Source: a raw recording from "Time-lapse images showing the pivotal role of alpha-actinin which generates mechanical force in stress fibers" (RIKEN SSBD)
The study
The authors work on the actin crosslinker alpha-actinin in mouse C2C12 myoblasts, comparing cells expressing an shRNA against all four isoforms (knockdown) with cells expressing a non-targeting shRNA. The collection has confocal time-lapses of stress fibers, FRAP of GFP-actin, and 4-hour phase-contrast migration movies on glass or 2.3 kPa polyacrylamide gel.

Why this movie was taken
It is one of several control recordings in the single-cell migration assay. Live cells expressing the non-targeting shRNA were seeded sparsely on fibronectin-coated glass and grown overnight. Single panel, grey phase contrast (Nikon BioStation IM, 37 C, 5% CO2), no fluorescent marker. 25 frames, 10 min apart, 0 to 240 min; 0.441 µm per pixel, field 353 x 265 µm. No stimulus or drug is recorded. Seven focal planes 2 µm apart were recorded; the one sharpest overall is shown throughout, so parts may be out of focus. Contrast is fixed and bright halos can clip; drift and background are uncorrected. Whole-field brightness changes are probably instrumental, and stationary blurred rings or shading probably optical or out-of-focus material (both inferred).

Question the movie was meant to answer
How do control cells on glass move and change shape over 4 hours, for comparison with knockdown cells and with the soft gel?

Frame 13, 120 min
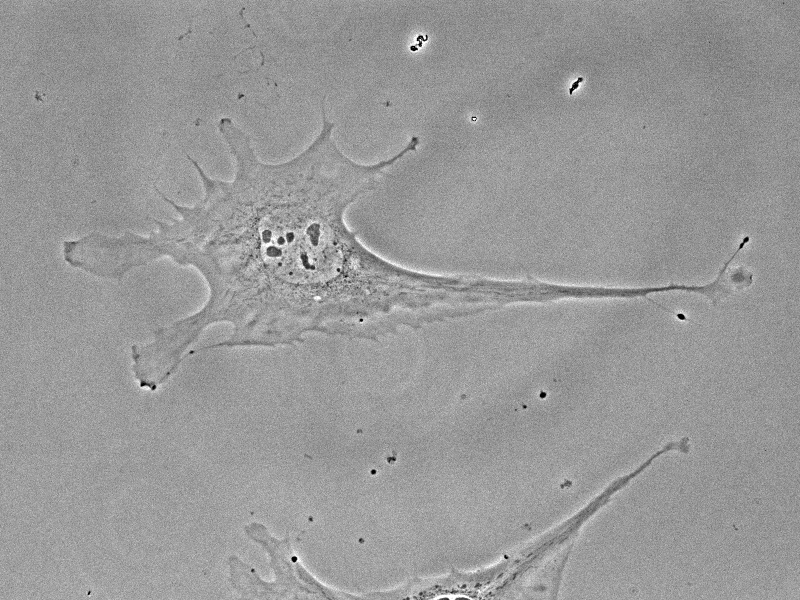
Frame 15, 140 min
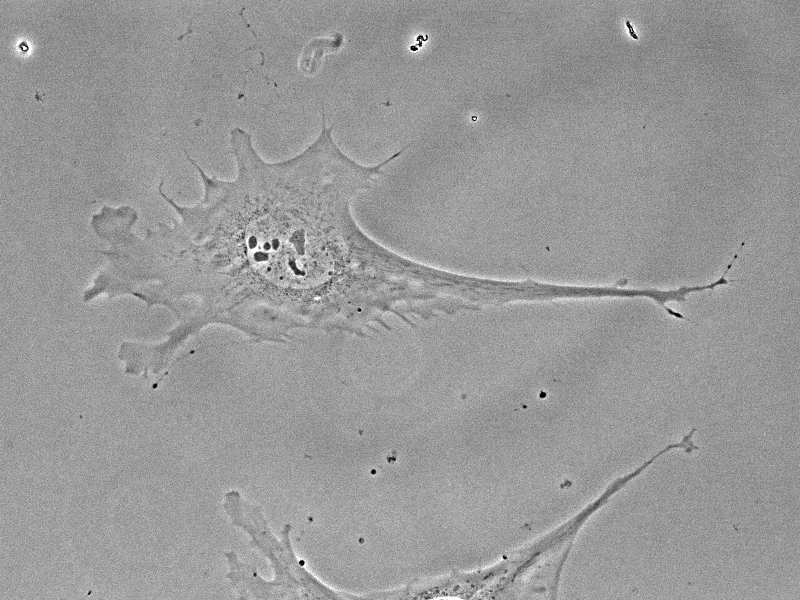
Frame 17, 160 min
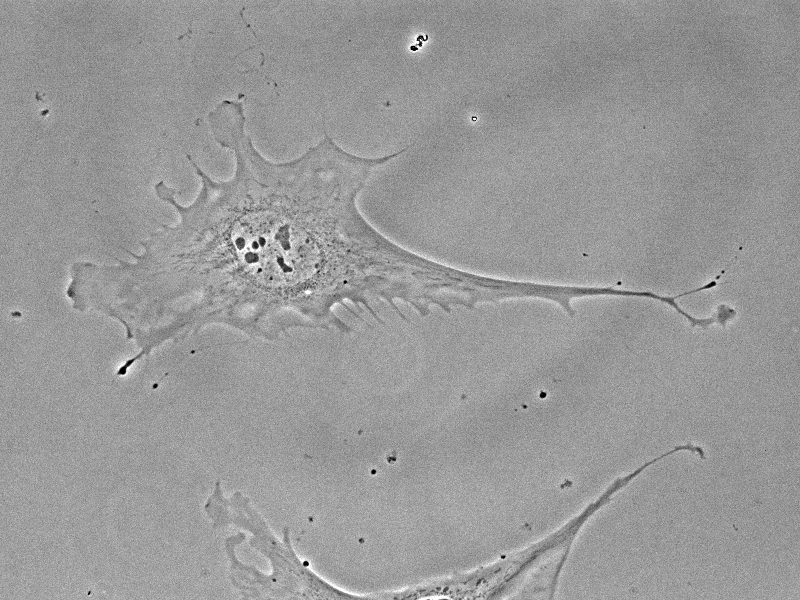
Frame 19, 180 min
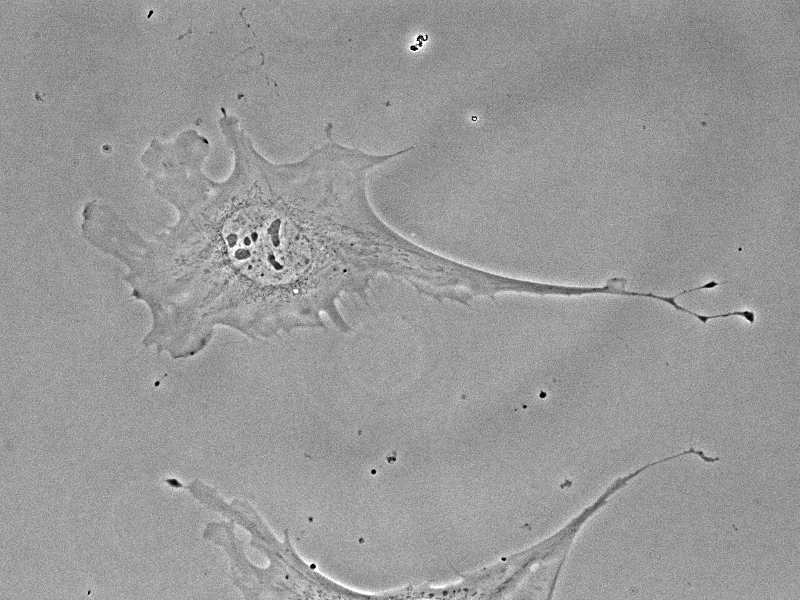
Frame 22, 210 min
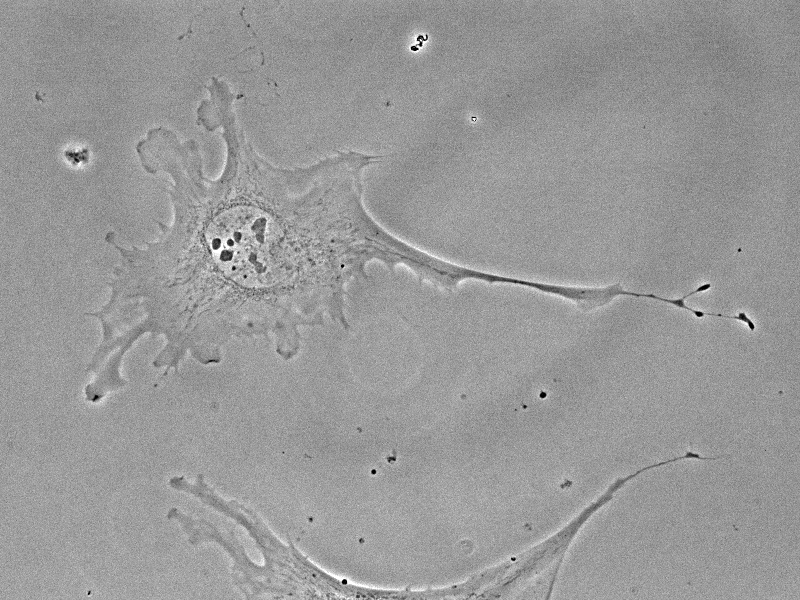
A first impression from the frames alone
Outward-moving protrusions recur on the tail, including after it has thinned to a tether. The notes treat the 200-240 min fans as one late event. Across the contact sheets, outward displacement of a fan on this arm appears several times. At 110 min a round fan sits short of the tip, and by 120 min a fan lies roughly 20-25 µm farther out. From 130 to 160 min a side branch thickens and carries a paddle and then a fan outward in successive steps. From 200 to 240 min fans lie roughly 10-25 µm farther out in each frame and end as a two-lobed tip. The last fan reaches the tip when the base is only a thin tether. Actin waves that travel to the tip are known in neurites, and the average pace here is similar. The inference is that a myoblast tail may produce wave-like protrusions that renew its grip and oppose release. Ten-minute sampling does not prove that successive fans are the same structure.

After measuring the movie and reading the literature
Sheet-like bulges travel along muscle-cell tails
In 2 of 4 control movies (one tail in each), thin flat bulges on a crawling muscle precursor cell's long tail appeared step by step nearer the tip in 3 of about 10 bulge episodes, at about 2-3 µm per minute, resembling the travelling actin waves of nerve-cell branches; whether each run is one moving bulge, and whether it helps the tail hold on, was not tested.

Limits first: at ten-minute intervals without an actin marker, nothing here proves that successive fans are one structure, and no tail was seen to let go. Over whole movies the fans show no significant outward bias (p=0.24 main, p=0.41 NT_1).

As this control myoblast crawls left it leaves a long arm behind on the right. The first reader saw thin fans on it at places progressively farther from the body and suggested travelling waves.

On two tails, one in each of 2 of 4 control movies, I count about 10 fan episodes, of which 3 are clear runs to the tip. In the main movie, one runs from about 43 µm along the arm at 200 min to about 113 µm at 240 min, a mean near 1.8 µm/min. Automatic peaks make its steps uneven (2, then 36 µm); by eye they are smoother. On arrival a compact tip bead becomes a two-lobed pad. The 110-120 min shift is a single step, 130-160 min is largely a branch growing along an old fibre, and one fan at 180-190 min stalls. Drift is small and no frame is repeated.

NT_1's tail carries two runs, at 110-140 and 150-180 min, near 1.7 and 3.0 µm/min, although static beads blur their last steps. The same tail has a run toward the body at 0-30 min and two episodes without clear travel. NT_11 shows no travelling fan in frames viewed, and NT_9 and one knockdown are equivocal; the other knockdown is unusable. Shuffling supports outward order only in later windows chosen after viewing (p=0.008 and 0.02).

The last fan sets off before the base thins and finishes on the thread. A thread can carry a fan; whether it can start one is unknown.

The likeliest explanation of the 3 runs, at about 65%, is a known one: growth-cone-like actin waves, which in neurites flare the membrane, run mainly tip-ward at 2-3 µm/min and enlarge the tip on arrival (PMC5741660). U251 cells have equivalent moving actin assemblies (PMC13400641), and C2C12 on suspended fibres have faster ruffles likened to cyclic actin waves (PMC7374753). The main rival is unrelated fans that sparse sampling makes look like runs.

Renewed grip and delayed release are unsupported beyond one re-spread tip. The record does not mention tail protrusions, and the probable source paper could not be read. What remains new is the setting, a myoblast tail on flat glass. LifeAct imaging every 15-30 s and laser-cutting the thread would settle identity and autonomy.

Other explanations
1. Independent lamellipodia arising and dying at separate sites, which 10-min sampling makes look like runs: about 23%. For: most episodes (7 of about 10) are not clear runs, steps are uneven, an inward run exists, whole-movie tests are not significant. Against: one four-step and two three-step monotonic runs of similar mean pace, though the last NT_1 steps are confounded by beads.
2. Passive movement of a bulge of cytoplasm or membrane as the tail collapses: about 10%. For: beads are common on these threads, and a dense shaft bead forms at 220-240 min. Against: the fans are thin, pale and ragged, unlike compact dark beads, and the shaft bead stays near the body while the fan moves away.
3. Outgrowth of a front or side branch along an old fibre: likely for much of 130-160 min and the 0-40 min tip. It does not explain 200-240 min or the NT_1 runs, where the tail already exists.
4. Drift, focus or repeated frames: under 2% as the source of the runs.

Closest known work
Nearest opened: PMC5741660 (passages), neuronal actin waves. Same: growth-cone-like, mainly tip-ward, 2-3 µm/min, flare the shaft, merge with and enlarge the tip. Differs: hippocampal neurites, actin labelled, not a retracting rear tail. What is left as new: the setting only, a myoblast tail on flat glass, without an actin marker.
PMC7374753 (opened): C2C12, fibroblasts and other cells on suspended fibres show actin-rich ruffles resembling cyclic actin waves (citing Guetta-Terrier 2015), 6.58 µm/min. Same cell line. Differs: aligned fibres, wave on the cell body spiralling round the fibre, faster. It narrows the novelty further.
PMC13400641 (passages opened): self-propelled actin assemblies in non-neuronal cells (U251), stated equivalent to neuronal waves. Differs: not a myoblast tail in the passages read.
PMC4805541 (not opened, abstract): actin waves move to neurite tips and transiently widen the shaft.
PMC5372798 (not opened, abstract): waves in neurites on stripes.
PMC6168249 (not opened, abstract): actin blobs in dendrites travel in both directions at about 1 µm/min and stall; relevant to the inward and stalled fans here.
Guetta-Terrier 2015 and Katsuno 2015 were known only as citations, not opened.

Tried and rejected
First segmentation followed a fixed diagonal shading band, so its width peaks at x about 600-680 px were discarded; background masking fixed this, though it still missed some faint fans (main 210 min, NT_1 170 min). Whole-movie direction tests gave no significant outward bias (main p=0.24, NT_1 p=0.41), so a general outward rule is rejected. Knockdown against control is not compared: one knockdown movie is out of focus and the other has short arms. Some 130-160 min displacement is better read as branch outgrowth along an old fibre.

